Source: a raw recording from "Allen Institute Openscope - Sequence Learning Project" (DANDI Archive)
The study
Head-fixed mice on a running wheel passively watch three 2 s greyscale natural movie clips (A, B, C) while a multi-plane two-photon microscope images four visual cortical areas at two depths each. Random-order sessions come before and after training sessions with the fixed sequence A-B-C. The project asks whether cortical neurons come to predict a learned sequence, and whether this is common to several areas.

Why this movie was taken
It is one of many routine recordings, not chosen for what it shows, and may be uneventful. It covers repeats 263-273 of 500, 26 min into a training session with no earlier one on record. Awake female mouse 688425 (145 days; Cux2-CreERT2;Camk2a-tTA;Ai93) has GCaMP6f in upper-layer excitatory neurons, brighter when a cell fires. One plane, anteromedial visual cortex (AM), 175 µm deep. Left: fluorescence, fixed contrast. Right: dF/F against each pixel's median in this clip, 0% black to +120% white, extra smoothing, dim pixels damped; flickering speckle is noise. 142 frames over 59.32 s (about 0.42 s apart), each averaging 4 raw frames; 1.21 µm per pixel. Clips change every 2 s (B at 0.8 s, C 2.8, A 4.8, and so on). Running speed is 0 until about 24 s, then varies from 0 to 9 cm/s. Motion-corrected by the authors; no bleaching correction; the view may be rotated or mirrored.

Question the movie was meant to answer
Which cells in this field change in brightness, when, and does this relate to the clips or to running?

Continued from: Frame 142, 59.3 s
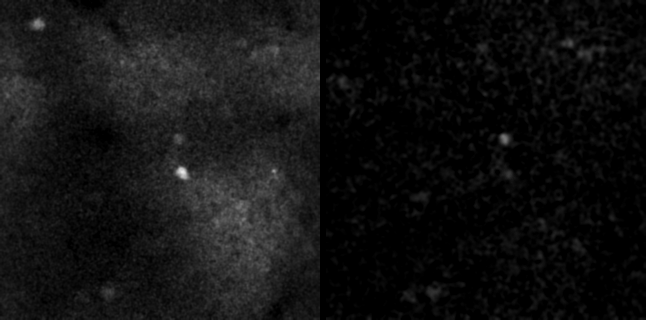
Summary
Layer 2/3 excitatory neurons in AM fire sparsely, and GCaMP6f reports most bursts as a brightening that fades within about a second. Small, changing sets of cells were active at rest and after running began at about 24 s.

The most regular cell, a soma on the side opposite the edge soma, brightened 0.5-1.2 s into clip A on all ten passes, strongly on seven (0.0, 5.9, 23.6, 35.8, 41.7, 47.5, 53.9 s). The edge neuron was high late in A on five of ten passes (0, 5.9, 12.6, 30.3, 54.3 s), often with dendrites lit. The central neuron kept a bright, nearly flat baseline, probably from high expression, until strong bursts at 42.1-42.5, 45.0-45.4 and 54.3-54.7 s. Each lit much of its arbor, most likely through back-propagating spikes, and the dendrites darkened well before the soma. Two left-edge sources fired in turn during B, an upper soma fired in C, and one below the central cell fired at C-to-A switches.

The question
Largely answered for the clips. Of 53 sources picked by their peaks, 28 recurred at a preferred moment of the 6 s sequence more than shuffled cycles predict (p < 0.01), against 0-2 at eight other repeat periods. Clear examples besides the A cell are the upper left-edge source, late in five of the last six B clips (26.1, 32.4, 44.6, 50.5, 56.4 s), and the upper soma, in five of the last six C clips (27.8, 39.5, 45.9, 51.7, 57.6 s). Responses are unreliable, many missing several passes. The edge and central cells are less certain: the central one burst twice late in A and once in C. Within fixed order, clip drive and anticipation cannot be separated, but in a random-order recording of this field four days later a soma at the A cell's position brightened in all seven A clips, whatever came before, and in no other clip.

For running, the mean number of active somata per frame, leaving out the edge and central cells, rose from 1.1 before 24 s to 2.6 afterwards, and followed running speed across 3 s bins (rank correlation 0.78). The rise was uneven, with near silence at 38.7-39.1 s. Elapsed time and movement through the focal plane are not excluded.

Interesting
1. Different cells mark different moments of the sequence: onset of A, mid-A, mid and late B, mid-C, and the switch from C to A. The cell at the C-to-A switch often starts before A (5.0, 28.6, 58.9 s), so it could signal the end of C or expect A. Confidence in the timing is good, in anticipation low. Random-order sessions, or omitting A after C, would test it.

2. The central neuron's arbor brightened widely and darkened from thin branches inward after its bursts. This suggests global back-propagation followed by faster dendritic calcium clearance. I am confident of the order, moderately of the cause. Faster imaging with simultaneous patch recording could separate clearance from weak distal spike invasion.

3. More cells were active at higher speeds here, whereas activity in AM during visual stimulation has been reported to correlate negatively with running on average, with more reliable responses (PMC8967903). Several B and C cells fired clearly only after running began, as higher reliability would predict. Confidence is low, with one period of intermittent running. Many rest and running bouts, with focus tracked, would test it.

